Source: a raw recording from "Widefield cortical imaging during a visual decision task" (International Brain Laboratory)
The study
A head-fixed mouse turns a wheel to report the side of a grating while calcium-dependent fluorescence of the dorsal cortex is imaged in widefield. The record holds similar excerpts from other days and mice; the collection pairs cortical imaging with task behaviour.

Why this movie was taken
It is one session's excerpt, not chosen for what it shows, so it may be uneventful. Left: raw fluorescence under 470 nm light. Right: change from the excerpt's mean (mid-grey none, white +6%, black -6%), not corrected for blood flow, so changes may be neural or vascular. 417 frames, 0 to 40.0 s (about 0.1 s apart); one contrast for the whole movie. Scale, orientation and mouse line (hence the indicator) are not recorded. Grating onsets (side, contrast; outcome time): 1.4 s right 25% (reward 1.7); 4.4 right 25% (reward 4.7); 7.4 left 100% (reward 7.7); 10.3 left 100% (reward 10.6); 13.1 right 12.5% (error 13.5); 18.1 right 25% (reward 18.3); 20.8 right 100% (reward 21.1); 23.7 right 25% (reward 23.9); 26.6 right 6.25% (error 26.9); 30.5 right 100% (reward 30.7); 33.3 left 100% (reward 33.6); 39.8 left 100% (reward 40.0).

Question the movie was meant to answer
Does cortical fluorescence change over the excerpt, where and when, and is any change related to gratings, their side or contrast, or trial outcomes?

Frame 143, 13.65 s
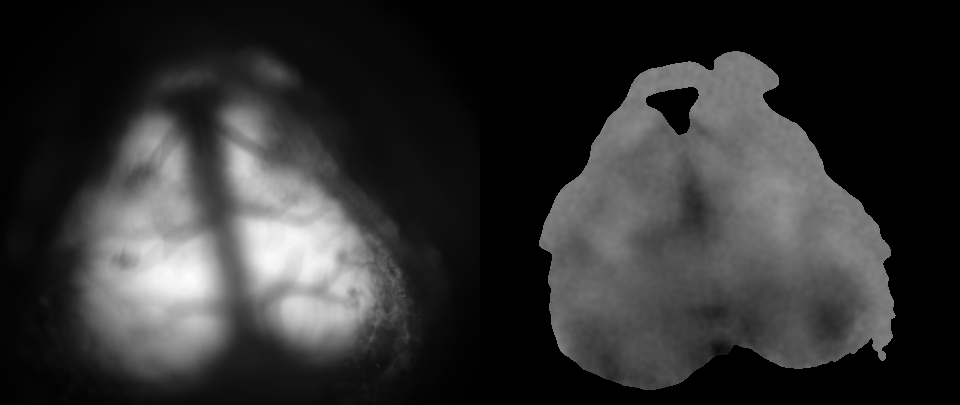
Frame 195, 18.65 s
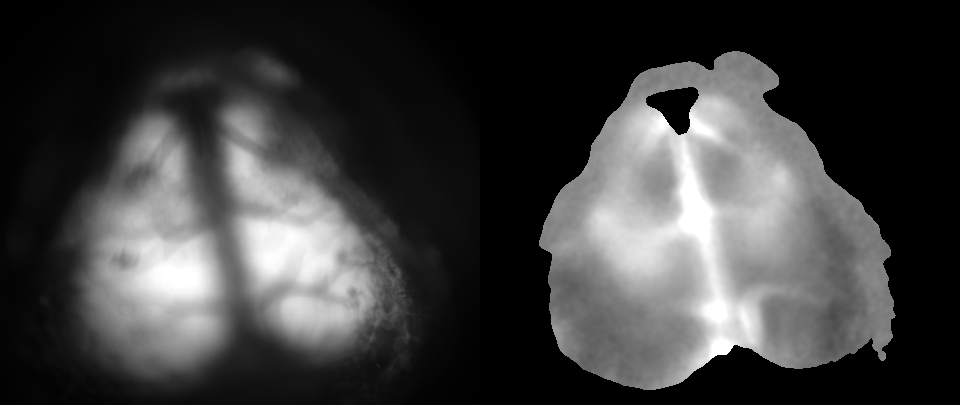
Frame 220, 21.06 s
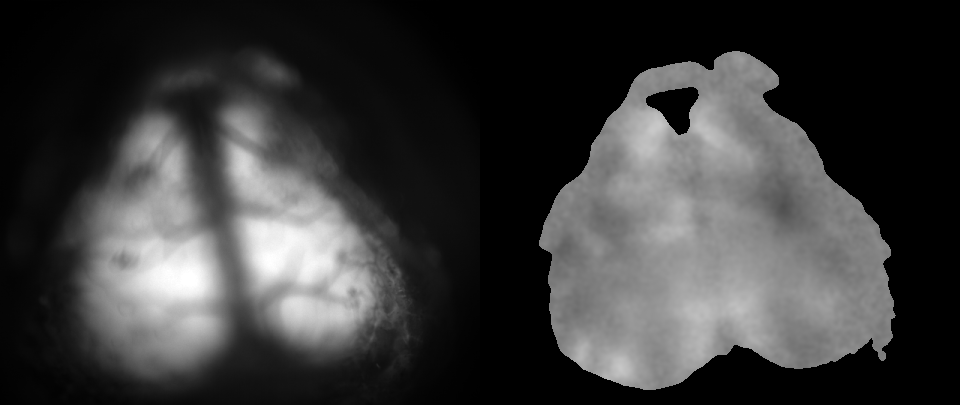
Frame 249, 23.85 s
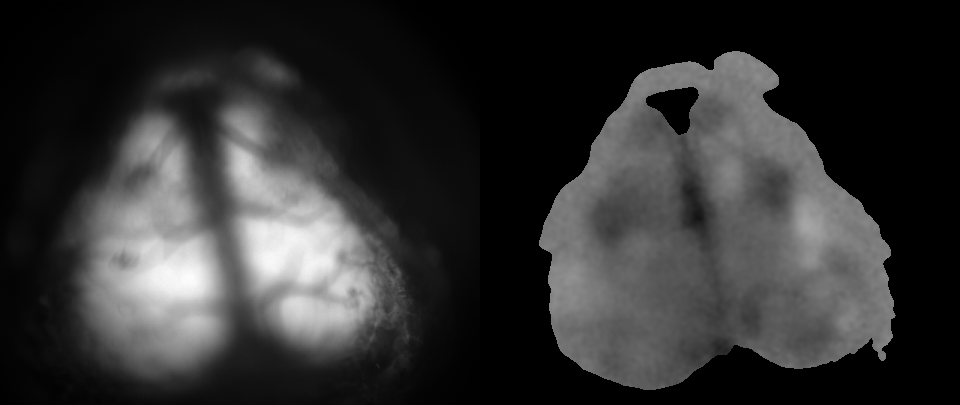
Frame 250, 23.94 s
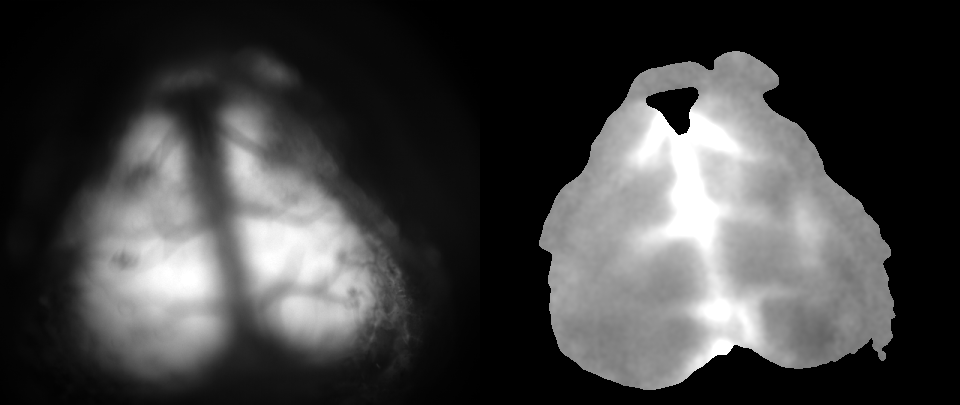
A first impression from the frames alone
Large veins flip from dark to bright within about 0.1 s at answers, with a sign that simple straining does not predict. Frames: at 13.46 and 23.94 s the sinus goes from below its mean to above +6% within about one frame, across its full width. Similar rises accompany all twelve answers, including both errors. Similar flips at 2.60, 24.90 and 29.42 s have no answer. Knowledge: flow recruited by local firing takes far longer, and more blood absorbs more light. Inference: bracing that raises venous pressure should fill the sinus and darken it, so brightening needs blood expelled, the sinus compressed by brain moving toward the skull, or an optical change from vertical motion. My earlier 'bracing raises venous pressure' account leaves this sign unexplained. If the link holds, the sinus could serve as a built-in movement signal and a strong contaminant of uncorrected task-aligned maps.

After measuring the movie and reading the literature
Midline brain veins lighten when mice answer
At 55 of 62 answers in six movies from four mice, the image of the large midline vein lightened sharply, within about 0.1-0.2 s where the timing is clearest; loss of blood squeezed out by movement is the likeliest cause but was not tested.

The cause could not be tested: these movies hold no blood-volume channel, lick, wheel or depth record, and the one available test for vein narrowing found none. What follows separates the event, which is clear, from its mechanism, which is inferred.

When mouse FD_21 answered, the dark sagittal sinus and veins running into it lightened within one or two frames. The sinus went from -2.8 to +7.2% at 13.46 s and -3.4 to +7.4% at 23.94 s. All 12 answers in this movie, 33 of 33 in this mouse's three movies, and 55 of 62 across four mice show a jump above 5%. FD_28 does so at only 5 of 10. Large steps are not confined to answers: 55 of 105 fall at outcomes and 20 stand apart.

Dark pixels exaggerate percentages, so I checked counts. The sinus gained more than cortex beside it in four of four main-movie events and in the largest steps of five other movies, but the frontal sinus gained only as much as its borders. Fast-change maps outline sinus and tributaries in five of five movies mapped.

Duration differs by outcome. After rewards the sinus stayed above its mean in 25 of 25 FD_21 trials, against 1 of 7 errors. FD_14 (7/7 vs 0/2) and FD_24 (7/7 vs 0/3) agree by that measure, although FD_24 is not significant relative to baseline. FD_28 goes the other way, 1/8 vs 2/2. Licking is a natural suspect, unmeasured here.

Blood absorbs light, so less blood along the midline is the simplest account. Lateral shifts were under 0.2 px and field edges moved about a fifth as much as the sinus, which argues against motion or a lamp step. Fine detail was not lost more than coarse, against defocus, though the images are soft and the same result fits added haze. Scattered cortical light surely contributes; it does not easily explain a sinus that falls to baseline while cortex stays raised. Axial brain motion remains open and could do the squeezing.

The sign is not surprising. Draining veins lose haemoglobin early at locomotion onset, intracranial pressure rises before locomotion and with twitches, and most dural vessels constrict in running. Left as new are the single-trial, answer-locked form and its unequal duration after reward and error. I judge it a new case of a known kind, mainly a caution: uncorrected midline maps can carry a fast, outcome-dependent signal that need not be neural.

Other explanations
1. Cortical light or haze scattered into the sinus, about 15%. For: cortex and sinus rise together; frontal-band count gain is equal; contrast loss nearly equal at all scales is also what added haze predicts; a 24 px blur term raises event R2 from 0.17-0.40 to 0.31-0.54. Against: sinus gains more counts than both sides in the largest steps of 5 of 5 other movies and in 4 of 4 main events tabulated, and falls faster than cortex. Caveat: the a check steps were chosen on the sinus, which favours it.
2. Defocus or axial brain motion without blood change, about 12%. For: vessel contrast falls with sinus brightness (r to -0.97); brain structures shift about 0.06 px. Against: fine detail (1-2 px) is not lost more than coarse (8-16 px): 0.64 vs 1.36, 0.96 vs 1.95, 1.29 vs 1.37% per +10% sinus in 3 movies; edge speckle falls 0.6%, right visual cortex 5.9%. But left posterior cortex falls only 1.9%, and images are soft, so this is not decisive. Axial motion may also accompany compression.
3. Lamp or screen light, <3%. For: off-brain background follows the sinus in main (r 0.78). Against: edge slope is only 0.16-0.23% per 1%.
4. Lateral motion, <3%: adds 0-0.06 R2.
5. Slow neurovascular or oxygenation response, <3%: too fast and brief.
6. Lock to the grating or tone, not movement: unresolved. FD_21 onset and outcome differ by 0.1-0.4 s; in FD_24 the steps scatter around both (SD 0.35 and 0.59 s).

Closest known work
Nearest opened: PMC11931294 (Eyre 2025): early fall in total haemoglobin in veins draining to the sagittal sinus and in meningeal veins at locomotion onset; ICP compression suggested, not measured. Same: vessel class, sign, movement context. Differs: treadmill locomotion, multi-wavelength spectroscopy of a local window, event averages. Left as new: visible on single trials, locked to choice answers, along the whole exposed sinus, and longer after rewards than errors in three of four mice. It also says a kHz two-photon study saw sharp constrictions of large veins near the sinus, not correlated with behaviour (not opened).
PMC4181491 (Gao and Drew abstract; opened): 29 of 40 dural vessels constricted in locomotion, peak -11.2%. Their 2016 full paper, PMC4764666, was unavailable.
PMC8802326 (opened in passages): ICP rises before locomotion and with twitches.
PMC12119086 (opened in passages): GFP brightening at locomotion onset attributed to vasoconstriction; chewing and licking move the brain.
Garborg 2025 bioRxiv: citation seen in a check, not opened.

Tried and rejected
Tests that could not be run: blood-volume channel, wheel, lick or body alignment, axial position, true sinus diameter. Came out against or neutral: trough narrowing (none), frontal-band count excess (none), answer exclusivity (55 of 105 large steps), FD_28 reward/error contrast (reversed), FD_24 sustained difference (p=0.38), lock to onset versus outcome (unresolved).
Processing: nothing was projected or trial-averaged to make the single-trial steps. The percentage panel exaggerates change in the dark sinus and clips at 6%, and the excerpt mean decides where "dark" becomes "bright"; raw counts in the left panel keep the step. At 10.4 Hz in 8 bits, rise time is known only to one or two frames and faster pulses alias. How frames were sampled from the raw recording is not stated. Post-reward spectrum peaks near 3.2 Hz in main, differs elsewhere: no rhythm claimed. A check returned nothing; rerun as checks. Trials were treated as independent; only 14 errors, four mice.

